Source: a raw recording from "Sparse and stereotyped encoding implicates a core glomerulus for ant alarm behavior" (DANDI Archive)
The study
The authors image odour-evoked calcium signals in the antennal lobe, the brain's first smell centre, of living clonal raider ants (Ooceraea biroi). They ask how alarm pheromones are represented across its glomeruli and how alike this is between individuals.

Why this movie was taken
It is one of many recordings, across ants and odours (alarm pheromones, general odorants, paraffin oil control), not chosen for what it shows. Here a worker, 92-99 days into adulthood, received the alarm pheromone 4-methyl-3-hexanol (48%) from 2.3 to 7.3 s. GCaMP6s in olfactory sensory neuron axons brightens as calcium rises. Right antennal lobe; up is lateral, right is anterior, though the picture may be rotated or mirrored. Two-photon, 40 volumes about 1.2 s apart, 0 to 47.18 s; 0.385 µm per pixel (each panel about 148 µm wide). Left: fluorescence, dim planes brightened. Right: largest dF/F among planes against the first two volumes, black 0% or less, white +197%; falls are not shown. Both combine 8 planes at 35-140 µm depth, so depth is lost and planes between are missing. Sideways shifts were corrected; depth drift and bleaching were not. Movement or drift can give speckle, patches or bright edges on the right.

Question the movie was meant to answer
Does fluorescence in the antennal lobe change around the odour period and, if so, where, when and for how long?

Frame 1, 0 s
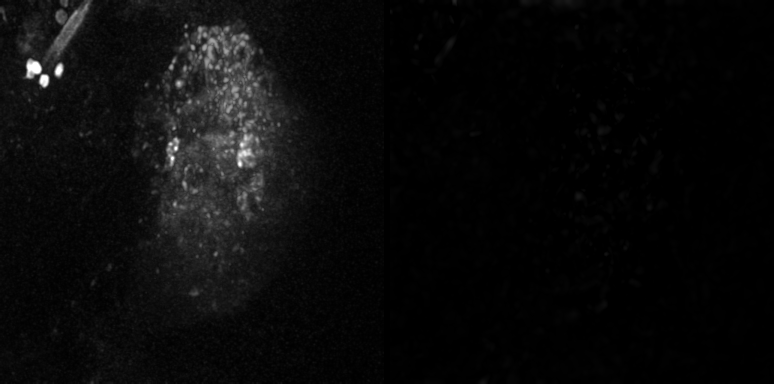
The antennal lobe is at rest, before any odour arrives. Olfactory sensory neurons in the antenna send GCaMP6s-filled axons into this oval neuropil, about 115 µm long here. In insects generally, axons sharing a receptor type converge on the same glomeruli, where they synapse onto projection neurons and local interneurons. Clonal raider ants have roughly 500 glomeruli, reflecting a greatly expanded receptor family. An odorant that binds a receptor depolarises its neurons, and spikes open calcium channels in their terminals. GCaMP6s brightening therefore reports input to the lobe, not its output.

The alarm pheromone 4-methyl-3-hexanol, due at 2.3 s, will test whether a danger signal recruits a few dedicated glomeruli or many.

Resting fluorescence outlines the lobe unevenly: dense puncta fill its lateral end, two brighter clusters flank its middle, and the medial end is dimmer and more diffuse. The puncta are probably axon varicosities or terminals, although some could be autofluorescent granules; their brightness mixes indicator amount with calcium, so it does not reveal activity. The bright bodies and fibre outside the lobe cannot be identified. The near-absent dF/F is expected, since this volume helps define the baseline, and its faint specks set the noise level for judging a response.

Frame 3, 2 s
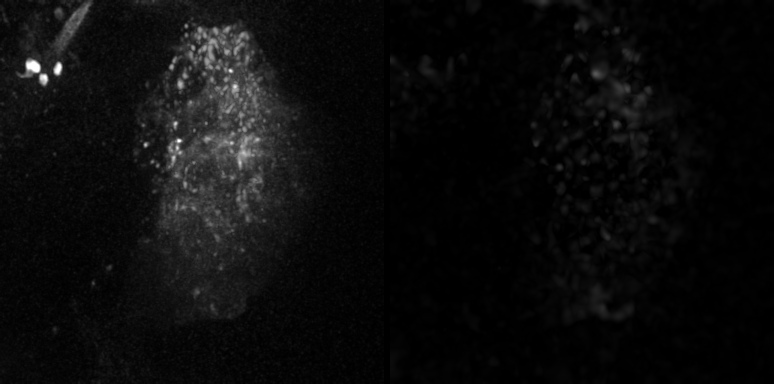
The brain has probably begun drifting in depth before the pheromone pulse, so this volume does not yet show a clear olfactory response. At about 2.4 s, sensory axons could only just be receiving input, and odour still has to reach the antenna, bind receptors and trigger spikes before GCaMP6s brightens.

Faint patches toward the lateral-anterior side and a lateral spot already show at 1 s, ahead of the valve. By 2 s weak dF/F dots almost the whole lobe and runs along its medial rim. The resting anatomy changes with it: lateral puncta rearrange, the paired mid-lobe clusters lose their earlier form, and a curved medial border comes into view. Structures outside the lobe change too. Calcium entry should brighten terminals without replacing one set of puncta with another, so different tissue entering the imaged planes fits better. Haemolymph pumping or muscle contraction could move the brain this way, although neither is visible here.

An early calcium rise may be hidden within the softer patches. A rise that strengthens in fixed, glomerulus-sized regions would support it.

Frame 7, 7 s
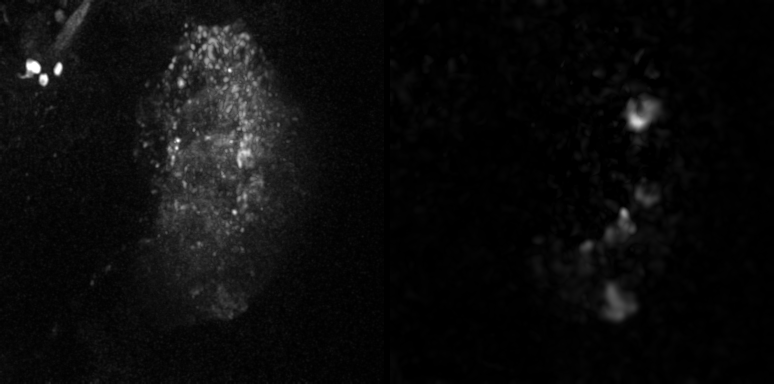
The alarm pheromone now appears to be driving calcium into the terminals of a small subset of sensory axons. Three areas emerge by about 6 s: lateral-anterior, central and medial. By 7 s they sharpen and are joined by smaller spots, giving roughly five or six patches along an irregular band, while most of the lobe stays dark. The lateral-anterior patch is strongest, about 13 µm across with a brighter rim, as expected if terminals concentrate in a glomerulus's outer shell. In honeybees, stained sensory axon branches are mainly restricted to the outer regions of glomeruli [PMC4148592].

Growth in fixed places while the speckle fades supports odour input over drift; the brain has probably settled back near its starting depth. The early soft patches did not build steadily, so they were probably mostly movement. The medial patch is least certain, since that rim also changed at 2 s.

The first clear signal comes 2.5-3.7 s after the nominal valve opening, long for transduction or GCaMP6s, so odour delivery probably adds most of it; a related study of this ant reports a 3 s delay in its olfactometer [PMC11265976]. Sparse input suggests few receptor types bind this alcohol strongly.

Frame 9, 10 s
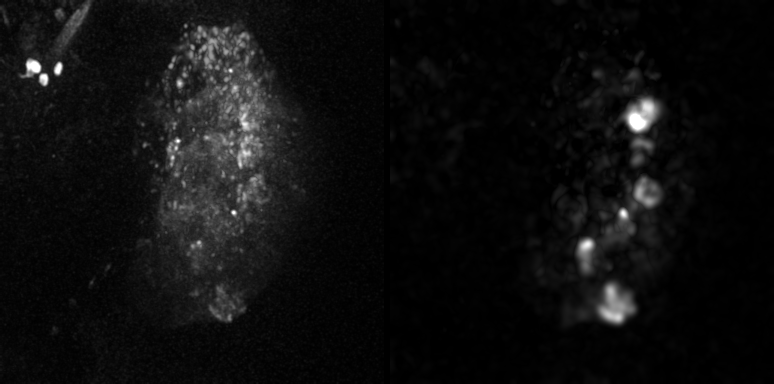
Sensory axons are still loading calcium in the same small set of sites, although the valve closed at about 7.3 s. The lateral-anterior glomerulus rises most by 8 s, then gains less, though its brightest part has reached the top of the measured scale. The one anterior to mid-lobe fills in steadily to a ring about 11 µm wide with a dimmer core, strengthening the idea that terminals occupy the outer shell. An elongated posterior-medial patch also climbs. The compact central spot, about 4 µm across, strengthens too, in dF/F and in the fluorescence itself, where it was dim at rest.

The medial patch barely changes until 8 s, then brightens by 10 s, and a compact lobed tuft stands out there in the fluorescence itself. This makes true input more likely than I judged at 7 s, though faint curved edges elsewhere suggest some renewed drift.

Continued growth fits the delivery lag, with odour probably still on the antenna, plus slow GCaMP6s. The unequal time courses may reflect different receptor affinities. Most glomeruli stay dark, so the response intensifies with little spread, adding only a weak arc and spot between the lateral-anterior glomerulus and the ring.

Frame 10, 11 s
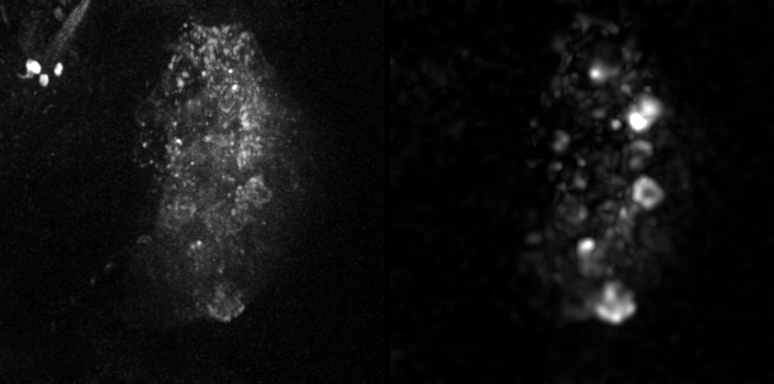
The brain has probably shifted in depth again, on top of a sensory response that persists about 4 s after the valve closed. Weak specks and arcs now cover much of the lobe, including its previously silent posterior side, while resting puncta rearrange and faint round outlines, probably other glomeruli, come into view. As at 2 s, simultaneous scattered change fits new tissue entering the planes better than many glomeruli suddenly being recruited. The sharp new lateral spot is therefore unproven; a late-responding glomerulus would have to stay bright there.

The strong glomeruli keep their places: the lateral-anterior and medial ones hold roughly steady, so calcium in their terminals is not yet clearly falling. The mid-lobe ring is brighter, with a darker core and a clearer outline in the fluorescence itself. This supports terminals lying in the shell, though a different section through it may exaggerate the rise. The central spot fades and the posterior-medial patch shortens, but one shifted volume cannot separate decay from displacement.

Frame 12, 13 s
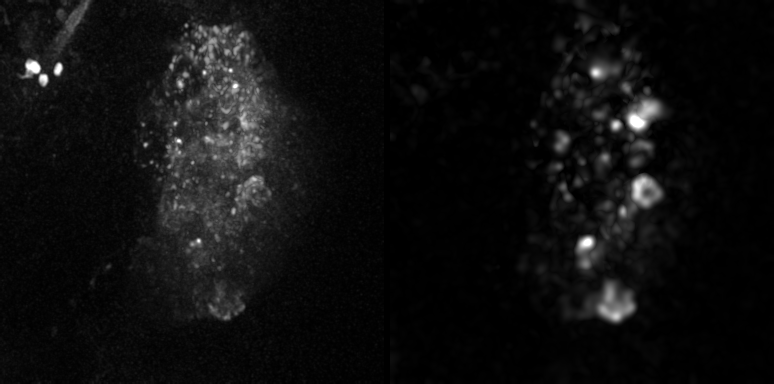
Calcium probably begins to ease in some sensory terminals while others hold, about 6 s after the valve closed. The medial glomerulus dims by about a fifth from 11 to 13 s. The lateral-anterior patch loses a similar amount: its anterior part softens, and the brightest part, still at the top of the measured scale, shrinks. The two parts may be neighbouring glomeruli or two cuts through one. The mid-lobe ring and the compact posterior-medial spot stay strong, so input has not ended together everywhere.

GCaMP6s typically decays over a second or more, so the indicator alone is unlikely to explain such persistence. Lingering odour at the antenna, or slow release of this alcohol from its receptors, could keep these axons firing. The falls remain tentative because the brain is still displaced: resting puncta keep rearranging, and the round posterior outline seen at 11 s fades.

The lateral spot dips at 12 s and recovers by 13 s, as does a small spot beside the lateral-anterior glomerulus. This shared flicker fits shifting tissue better than late recruitment, leaving the active set essentially unchanged.

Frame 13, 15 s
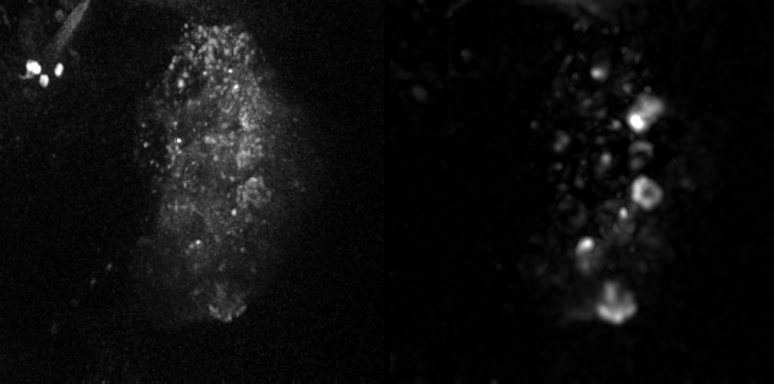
The sensory axons of the main responding glomeruli stay loaded with calcium more than 7 s after the valve closed, while much of the weak signal around them fades. The lateral-anterior patch and the mid-lobe ring each ease by roughly a tenth, and the posterior-medial spot by a little more. The medial glomerulus does not continue the dimming I noted at 13 s, so that fall may have been partly displacement.

The lateral spot, the small spot beside the lateral-anterior glomerulus and a posterior patch all weaken together. This fits the brain moving partway back toward its baseline depth, although brief weak inputs ending could look the same. The compact central spot brightens again as the brain returns, as expected if it lies at that depth. A faint arc between the lateral-anterior glomerulus and the ring keeps its shape and place, so it is probably a weakly driven glomerulus with terminals in its shell.

Such persistence suggests continuing input, probably from lingering odour or slow receptor deactivation, and still in only a few glomeruli.

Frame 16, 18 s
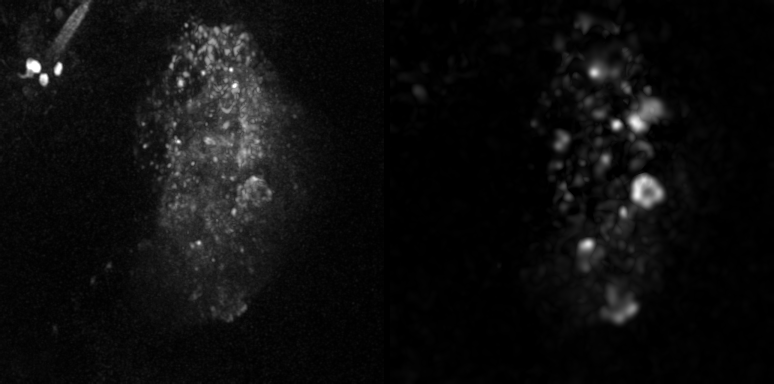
Sensory input to the main glomeruli probably persists more than 10 s after the valve closed, while the brain rocks in and out of its baseline depth. The medial glomerulus dims at 16 s, largely recovers at 17 s and dims again at 18 s. The lateral spot does the reverse at the end, nearly vanishing at 17 s and returning at 18 s as speckle spreads and the resting puncta rearrange. Calcium is unlikely to flip in opposite directions in separate glomeruli like this, so tissue movement fits better. The lateral spot thus fails the test of staying bright and is probably not a late responder.

Comparing the calmer volumes, 15 and 17 s, the mid-lobe ring holds while the lateral-anterior glomerulus loses about a tenth and its brightest core shrinks, continuing the easing seen at 13 s; its calcium is probably starting to clear. The posterior-medial spot eases slightly. The sharper lateral-anterior dip and fuller ring at 18 s may be partly a change of section. The arc between them survives throughout, strengthening the case for a weakly driven glomerulus. Lingering odour or slow receptor deactivation remains the likely cause of this persistence.

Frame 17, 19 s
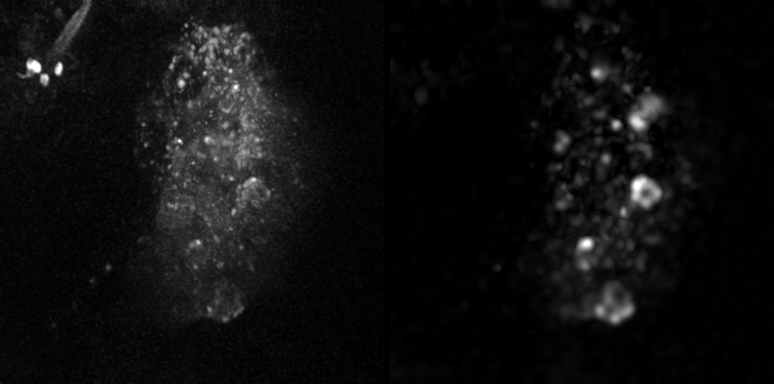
The medial glomerulus probably still receives sensory input about 12 s after the valve closed, and a different section through it now shows its structure. The partial crescent of 18 s becomes a nearly closed outline about 15 µm across with a darker interior, and a matching rounded border appears in the fluorescence itself. This fits terminals concentrated in a shell, as in the mid-lobe ring. It also suggests that the dimming at 18 s was partly a change of section rather than falling calcium. However, resting terminals moving into planes that were dim at baseline could draw a similar outline, so its extra signal is not proof of renewed input.

Faint speckle spreads through the medial half at the same time, and the posterior-medial spot brightens, as continued displacement would produce. The mid-lobe ring is about as strong as at any time so far. The lateral-anterior glomerulus keeps its place but now averages roughly 40% below its 11 s level, so its terminals are probably clearing calcium while the mid-lobe ones stay loaded. No new site is convincingly recruited.

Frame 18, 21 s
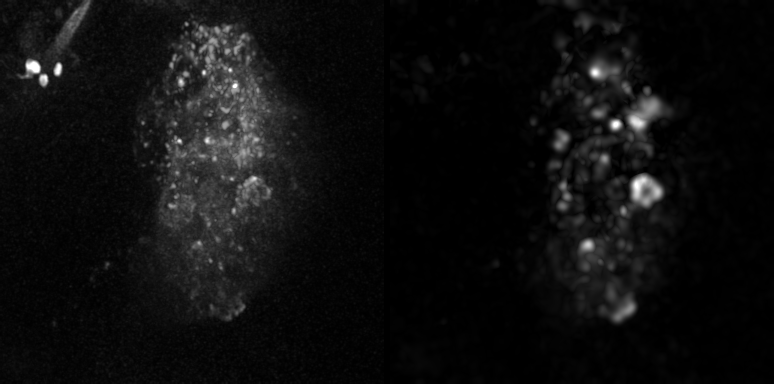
The mid-lobe glomerulus probably still holds raised calcium in its sensory terminals more than 13 s after the valve closed, while renewed brain displacement obscures its neighbours. Its ring keeps its strength, dark core and place, and its lobed outline remains clear in the fluorescence itself.

The medial glomerulus instead loses most of its outline within about a second, leaving one bright anterior edge, and its rounded border vanishes from the resting anatomy too. Fading calcium alone should dim a shell in place rather than remove its shape, so this supports a change of section. With planes about 15 µm apart, a glomerulus of similar size can slip partly between them; the mid-lobe one may simply sit better centred on a plane.

Long faint arcs and a chain of posterior spots appear at the same time, again more like shifted tissue than recruitment. The posterior-medial spot dims, possibly from real decay, but this volume cannot show that.

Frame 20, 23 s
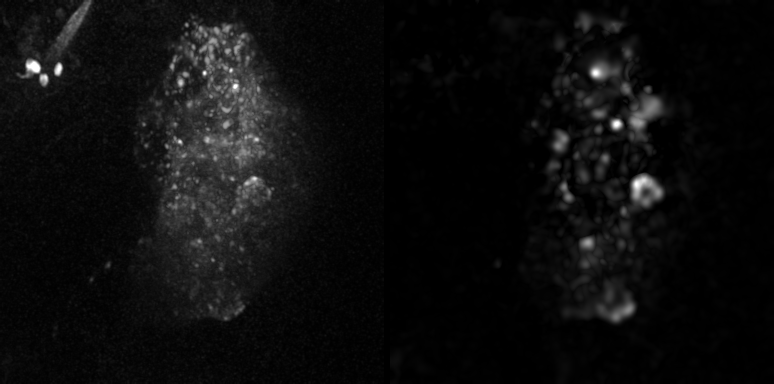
Sensory terminals in the lateral-anterior glomerulus continue to clear calcium, nearly 16 s after the valve closed. Its signal falls by about a quarter at 22 s and stays there at 23 s, about half its 11 s level; its formerly brightest, posterior-medial part weakens most, leaving a soft, even patch. The lateral spot and the small spot beside this glomerulus, which earlier tracked displacement, hold nearly steady, so a depth change is a weaker explanation than before, though not excluded. The weak arc between it and the ring also fades, losing over a third from 21 to 23 s, so this weakly driven glomerulus is probably clearing too.

The mid-lobe ring keeps its shape and most of its strength, down about a fifth, while the posterior-medial spot loses about a quarter by 23 s. Such unequal fading would fit receptors that release the alcohol at different rates, or different sensitivity to a falling odour concentration, but this is a guess.

The medial glomerulus regains a broad crescent as a weak band appears along the lobe's rim, and the long arcs break up. These changes again look like local tissue movement, so the crescent is not evidence of renewed input.

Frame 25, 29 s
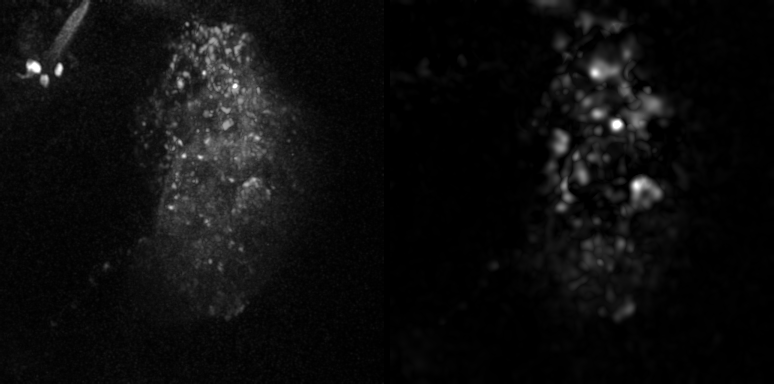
Calcium is clearing slowly from the main sensory terminals, about 22 s after the valve closed, although displacement still distorts the picture. The lateral-anterior glomerulus sinks by about a fifth from 23 to 28 s, with only a flicker in its posterior-medial part at 25 s, and rises at 29 s as signal spreads elsewhere too. The mid-lobe ring also loses about a fifth, unevenly and most on its anterior side, but stays the strongest glomerulus-sized response. Several seconds of shallow decline would fit odour clearing or receptors deactivating gradually; bleaching could contribute a little.

The posterior-medial spot fades to 27 s, returns partly at 28 s and dissolves into a patchy area at 29 s, while the medial crescent shrinks to a fragment. Fresh signal along the posterior side at 29 s, and a band outside the lateral end from 24 s, point to renewed tissue movement. The small spot beside the lateral-anterior glomerulus brightens, but it is only about 5 µm wide and coincides with a compact resting punctum, so it is more likely a displaced granule or varicosity than late recruitment.

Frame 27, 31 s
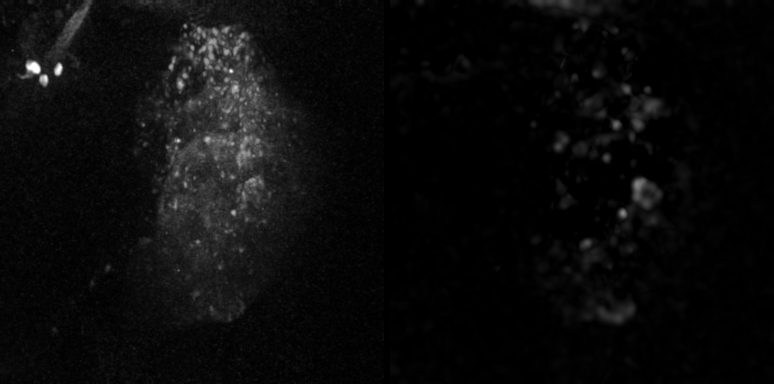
The brain has probably jumped back toward its baseline depth, giving a cleaner look at the calcium left in the sensory terminals nearly 24 s after the valve closed. Little changes to 30 s; then, within one volume, the lateral spot and most posterior patches collapse while resting puncta rearrange and a curved border appears across the mid-lobe. So many sites losing signal together fits moving tissue better than calcium clearance. The small spot beside the lateral-anterior glomerulus fades along with its bright punctum, supporting a displaced granule or varicosity.

Against this collapse, the compact central spot just medial to the mid-lobe ring reappears, at the same place where it responded from 6 s. It is about half as strong as at its height but well above its resting level, so these terminals probably still hold calcium.

The mid-lobe ring survives in place, dimmer but more evenly closed around its dark core, so the anterior weakening I noted at 29 s was probably partly a change of section. The lateral-anterior glomerulus keeps only a soft patch. Calcium therefore probably remains modestly raised in these sites, although hidden falls and an inexact return limit this reading. The medial crescent broadens as other signals drop, again pointing to movement rather than renewed input.

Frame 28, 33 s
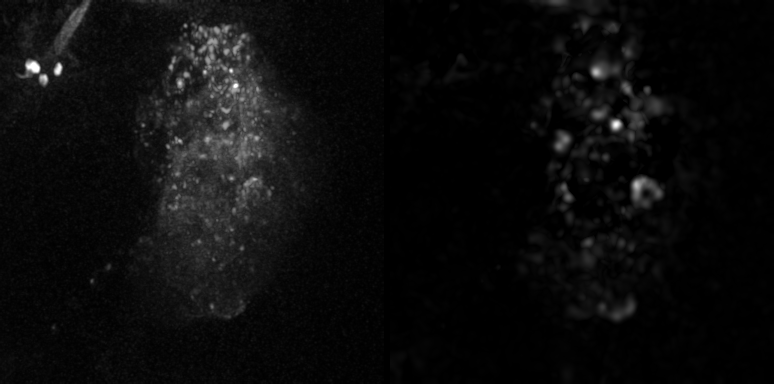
The brain has probably slipped away from its baseline depth again, so the sites that brighten nearly 26 s after the valve closed are unlikely to mark renewed odour input. The lateral spot, the small spot beside the lateral-anterior glomerulus and several posterior spots return together, while the mid-lobe border seen at 31 s disappears from the resting anatomy. The compact central spot just medial to the mid-lobe ring vanishes and its bright punctum dims, as expected if these terminals, which responded early, leave the imaged planes.

The mid-lobe glomerulus keeps its ring, with a darker core and stronger posterior-lateral side. Its persistence through both brain positions favours calcium still raised in shell terminals, but the sharper contrast could be a change of section. The lateral-anterior glomerulus keeps a weak, diffuse patch that does not fall further, although its anterior part dims; with tissue moving around it, this cannot separate residual calcium from displaced terminals. The medial crescent narrows, but the shifting lobe rim still makes it unreliable.

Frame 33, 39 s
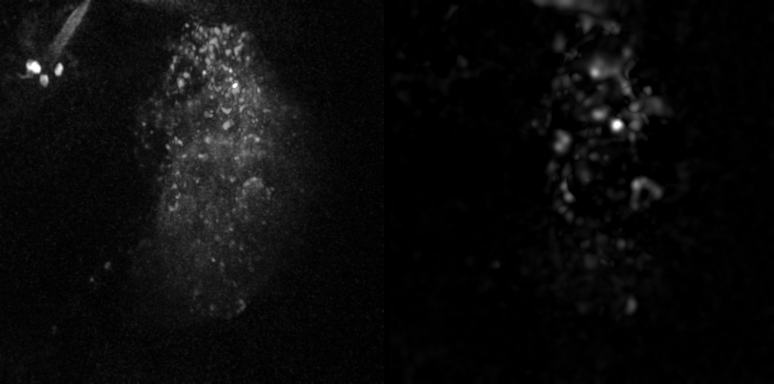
Calcium is probably still clearing from the mid-lobe glomerulus's sensory terminals, nearly 32 s after the valve closed. Its ring holds to about 35 s, then dims and opens on its medial side by 36 s, leaving a weaker horseshoe at 39 s, about 40% below its 33 s level. The lateral spot, the posterior patch and the small spot beside the lateral-anterior glomerulus, which earlier tracked displacement, stay in place without fading together, and the resting anatomy barely changes, so the brain seems to have settled at its shifted depth. That makes falling calcium a better explanation than before, although the lopsided opening suggests some change of section, and bleaching could add slightly to the fall.

The lateral-anterior glomerulus keeps a weak patch that does not decline over these seconds. A level this steady beside a fading ring may be displaced resting tissue rather than slow calcium, so its true level is unclear. The medial crescent flickers and ends as a small anterior fragment, too unstable to show decay. The small bright spot, still matched by a resting punctum, remains more likely a displaced varicosity or granule than odour input.

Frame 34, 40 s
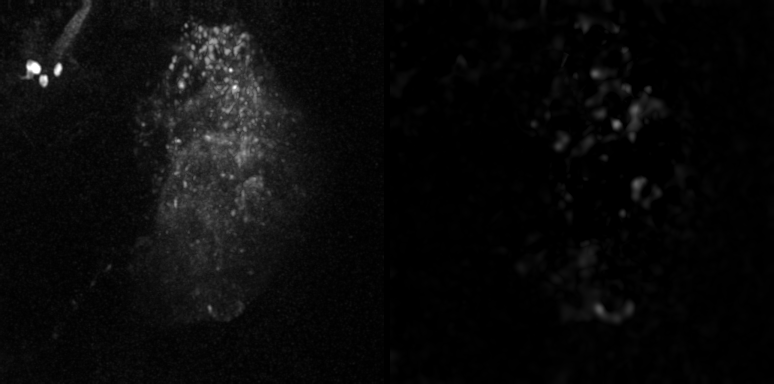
The brain has probably jumped back toward its baseline depth, nearly 33 s after the valve closed, close to the position it held at 31 s, so the two volumes can be compared. Between them the mid-lobe ring has lost more than half its signal and the central spot has fallen steeply. Calcium has therefore probably cleared substantially from both sets of terminals, leaving a modest residue.

The lateral spot, the small spot beside the lateral-anterior glomerulus and most posterior specks dim together within one volume. Resting puncta rearrange as the curved mid-lobe border returns, much as at 31 s, so moving tissue explains this collapse better than simultaneous calcium clearance.

A faint piece on the medial side makes the mid-lobe ring look more closed than at 39 s while its anterior side thins, so the opening seen then was partly a change of section. The lateral-anterior glomerulus keeps a faint patch, little weaker than at 31 s, while its surroundings darken, leaving a small residual calcium signal possible there.

The medial fragment widens into a U-shaped arc, matched by a rounded outline in the fluorescence itself. This again fits its shell moving into the plane rather than renewed odour input.

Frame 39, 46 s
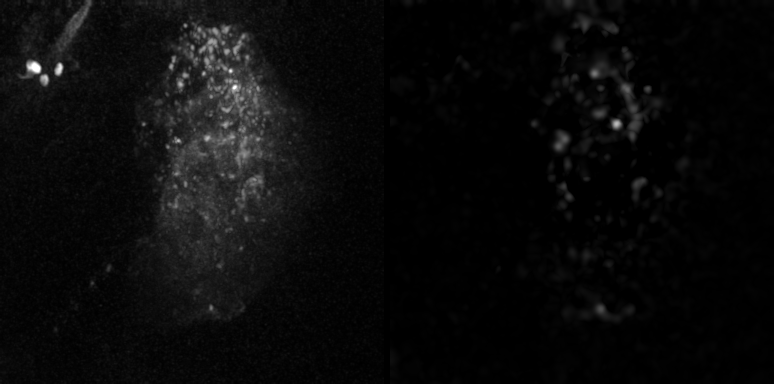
Calcium is probably still slightly raised in the mid-lobe glomerulus nearly 34 s after the valve closed, before the brain slips partway from its baseline depth again. At 41-42 s the small spot and posterior patch that track displacement are weak, yet the mid-lobe ring stays closed or nearly so. The lateral-anterior glomerulus shows a soft patch, no stronger than before, which may be residual calcium or the result of an inexact return.

The medial arc sinks almost to noise at 41 s, then flickers back as a faint curve. A loss this fast fits its shell leaving the plane, and leaves no clear residual calcium there.

By 44 s the displacement-tracking spots return sharply, and a thin curved band replaces most of the lateral-anterior patch. The mid-lobe ring weakens to a horseshoe by 46 s, probably through slow clearance plus a change of section. No new glomerulus is convincingly recruited.

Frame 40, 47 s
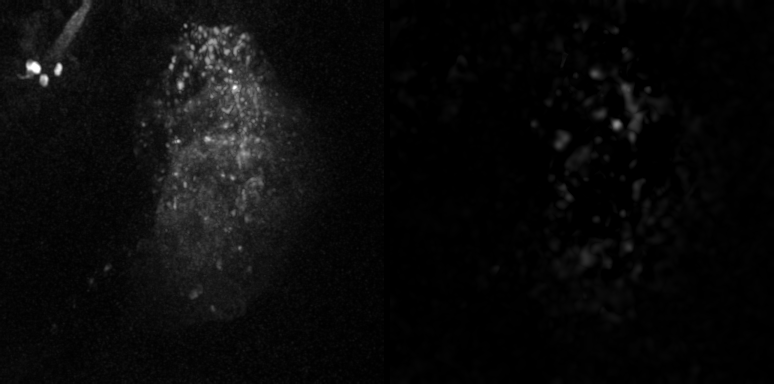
The recording ends with the brain probably shifting only slightly, and with the last traces of odour-driven calcium, nearly 40 s after the valve closed, close to noise. The mid-lobe horseshoe shrinks to a weak hook within about a second, and its rounded outline also blurs in the resting anatomy, which fits a small change of section better than sudden calcium clearance. The medial arc disappears while faint diffuse patches emerge between it and the mid-lobe, again more like moving tissue than recruitment. The displacement-tracking spots dim but survive and the mid-lobe border strengthens, so any return toward baseline depth is partial. The thin band beside the lateral-anterior glomerulus barely changes, but it is not its original patch.

Overall, the pheromone probably drove input to a few glomeruli from about 6 s. The lateral-anterior one began to clear by about 13 s and the mid-lobe one only from about 21 s, then declined slowly over tens of seconds, probably through lingering odour or slow receptor deactivation. Movement leaves their endpoint unknown.

